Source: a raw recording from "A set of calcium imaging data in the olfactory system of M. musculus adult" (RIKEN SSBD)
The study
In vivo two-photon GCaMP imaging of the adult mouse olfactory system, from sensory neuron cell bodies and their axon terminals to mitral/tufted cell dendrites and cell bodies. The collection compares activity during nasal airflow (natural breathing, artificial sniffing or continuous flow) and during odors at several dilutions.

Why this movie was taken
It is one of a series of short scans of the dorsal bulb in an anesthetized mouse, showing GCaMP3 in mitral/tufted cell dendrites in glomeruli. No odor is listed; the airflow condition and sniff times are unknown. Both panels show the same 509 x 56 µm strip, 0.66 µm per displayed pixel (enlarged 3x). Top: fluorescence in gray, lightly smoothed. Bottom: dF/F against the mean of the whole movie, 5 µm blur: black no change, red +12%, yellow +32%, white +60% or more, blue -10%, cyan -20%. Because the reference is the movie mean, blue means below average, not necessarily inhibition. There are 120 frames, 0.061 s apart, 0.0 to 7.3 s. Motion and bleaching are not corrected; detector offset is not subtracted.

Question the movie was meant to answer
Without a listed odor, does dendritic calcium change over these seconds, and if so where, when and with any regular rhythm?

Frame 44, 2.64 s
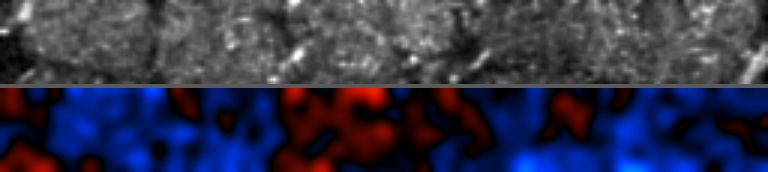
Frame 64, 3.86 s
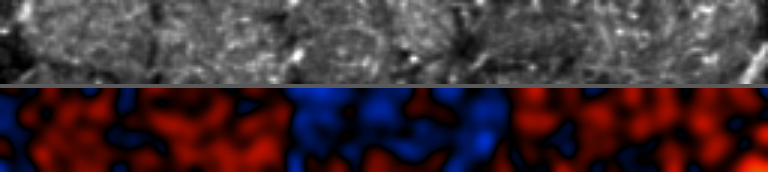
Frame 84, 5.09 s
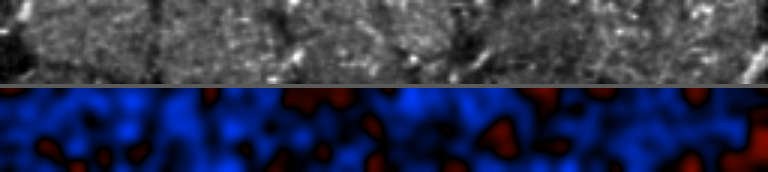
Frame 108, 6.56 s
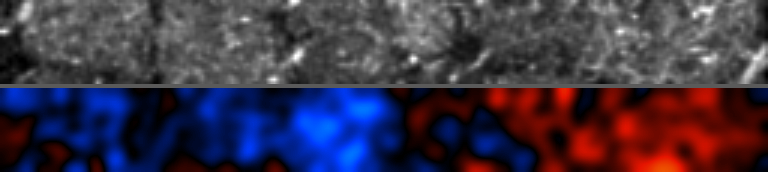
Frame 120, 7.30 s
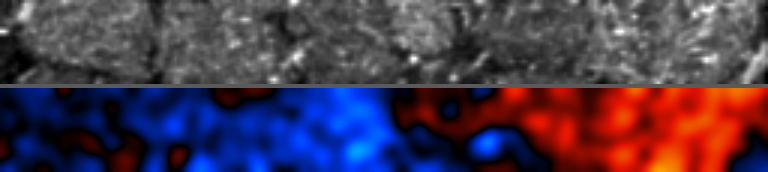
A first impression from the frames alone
Neighbouring glomeruli take turns across a sharp border. Seen: the large one is high with the small one low at 1.84 and 6.01 s, and the reverse holds at 2.88, 4.54 and 7.05 s. Both rise at 4.36 s, so they are not simply opposed. The border matches the anatomical edge in the raw panel. Known: each glomerulus receives axons of one receptor type, and periglomerular and short-axon cells link them. Inference: separate input phases, or lateral inhibition that sometimes wins over shared drive.

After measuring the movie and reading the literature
Two touching glomeruli differ without alternating
Two touching processing units in a mouse's olfactory bulb brighten on their own schedules across a narrow edge, but in this one 7-second recording their opposite moments were no more common than chance.

What failed first: the test for alternation came out against the claim, and the tests for cause (sensory axon imaging, inhibition block, breathing trace, calcium-insensitive channel) cannot be run on these files.

A glomerulus is a ball of neuropil where axons of one receptor type meet the dendrites of its own mitral and tufted cells. The first reader saw a large and a small glomerulus taking turns across a sharp border and suggested separate input phases or lateral inhibition.

The description holds for one pair in one movie. At 1.84 and 6.01 s the large one is high and the small one low; at 7.05 s the reverse; at 2.88 and 4.54 s the small one is high while the large one is near its mean; both rise at 4.35 s. Split halves agree at r = 0.97 or better, motion would give only 0.02%, and the change-over takes about 12 µm at the anatomical gap.

Taking turns is not supported. Opposite frames number 10 against 12.8 expected by chance, and same-direction frames 18. Of 21 cycles, strong peaks occur in both in 3, only the large in 5, only the small in 3 and neither in 10 (p = 0.63). Correlation is +0.23, or +0.14 without the rhythm, and no lag is significantly negative. Added suppression with slope 0.75-1 was usually detected, but 0.25-0.5 often was not.

Some results go the other way. After peaks of the small glomerulus the rhythm-removed large one falls by 3.4-3.7% (5 peaks, p = 0.07-0.09). Out-of-focus light could add false positive correlation; subtracting 10-30% of the neighbour turns it negative, though that step creates negative values by itself. Weak inhibition is therefore not excluded. Full independence is also too strong, since faster signals share the rhythm (r = +0.37).

The large glomerulus follows 2.9 Hz and lags region A by about 50 ms; the small one is barely rhythmic (6%), with slower events. Their mutual phase difference is small and unsteady, so phase alone does not explain the pattern. Breathing as the source is inferred.

Excess opposition occurs in 0 of 16 adjacent region pairs over three movies, but weak correlation in only 6 of 16; other neighbours move together. Because colour is relative to the movie mean, unrelated regions will show red against blue, and choosing still frames favours such moments. This display and excerpting can produce the look of turn-taking, though not the underlying separate signals. The 5 µm blur limits the border estimate, and 0.061 s frames limit timing.

The nearest opened paper reports ongoing activity more correlated within than between glomeruli. What remains is one mitral/tufted example. The source paper could not be read.

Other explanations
1. Inhibition between L and S: predicts excess opposition or a fall at the other's peaks. Not seen in opposite frames, cycle counts, residual r or S at the 8 L peaks (+2.7%). The fall of L after S peaks (n = 5, p = 0.07-0.09) is the only hint for it. Slopes of 0.75-1 would usually be detected, 0.25-0.5 often not. About 12%.
2. Fixed phase difference alone: the L-S difference is only about 29 degrees overall and 9-37 degrees by third, with S weakly locked. It does not explain which cycles carry large events. About 5%.
3. Out-of-focus light from one glomerulus in the other hides real opposition: cannot be measured here; contained in the uncertainty of rival 1.
4. Motion, noise, display or scan artefact: under 2%. Blood-flow or absorption change: not testable without a second channel; I judge it small. Remainder: unknown causes.

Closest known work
Nearest, opened: PMC6397951: in urethane-anesthetized mice, pre-odor calcium fluctuations of juxtaglomerular cells are more correlated within one glomerulus than in other pairs (Fig. 4D, 135 and 705 pairs); odor onset latency is glomerulus-specific. Same: ongoing activity organised by glomerulus. Differs: interneuron cell bodies, no turn-taking test. Left as new: only one example in mitral/tufted dendrites, with a count against alternation.
PMC3610170 (opened): each sniff gives a small response in all glomeruli without odor. Differs: mainly odor responses.
PMC5179112 (opened): respiration drives bursts without odor, and stimulating inhibitory glomeruli reduces them; this favours inhibition as a possible mechanism.
PMC6367436 (opened): strong lateral inhibition is scarce, about 5% of stimulated spots.
PMC6597857 (opened): clean-air responses rare (22 of 231 superficial tufted, 0 of 89 mitral cells); inhalation-linked suppression also occurs.
PMC13116878 (opened): basal activity differs between glomeruli and is similar within one.

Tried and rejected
Opposition in raw, high-passed, slow (<1.5 Hz), rhythm-removed and neighbour-regressed traces: r positive in all. Lag search, 21 lags with phase-randomised surrogates: L-S minimum -0.30, p = 0.59; maximum +0.25, p = 0.73. S after L peaks: rises 2.4-3.7% in four windows, n = 8, p(low) 0.87-0.94. L after S peaks: raw p 0.18-0.82, residual p 0.07-0.36, n = 5-6; suggestive at most. Mutual subtraction of 10-30%: r becomes negative, partly by construction. Independence is not general: B-L stays correlated after rhythm removal (+0.39, p = 0.017) and A-B and D-E strongly so. A local patch at the top of S near 5.2-5.4 s makes its halves diverge; no named moment uses it.

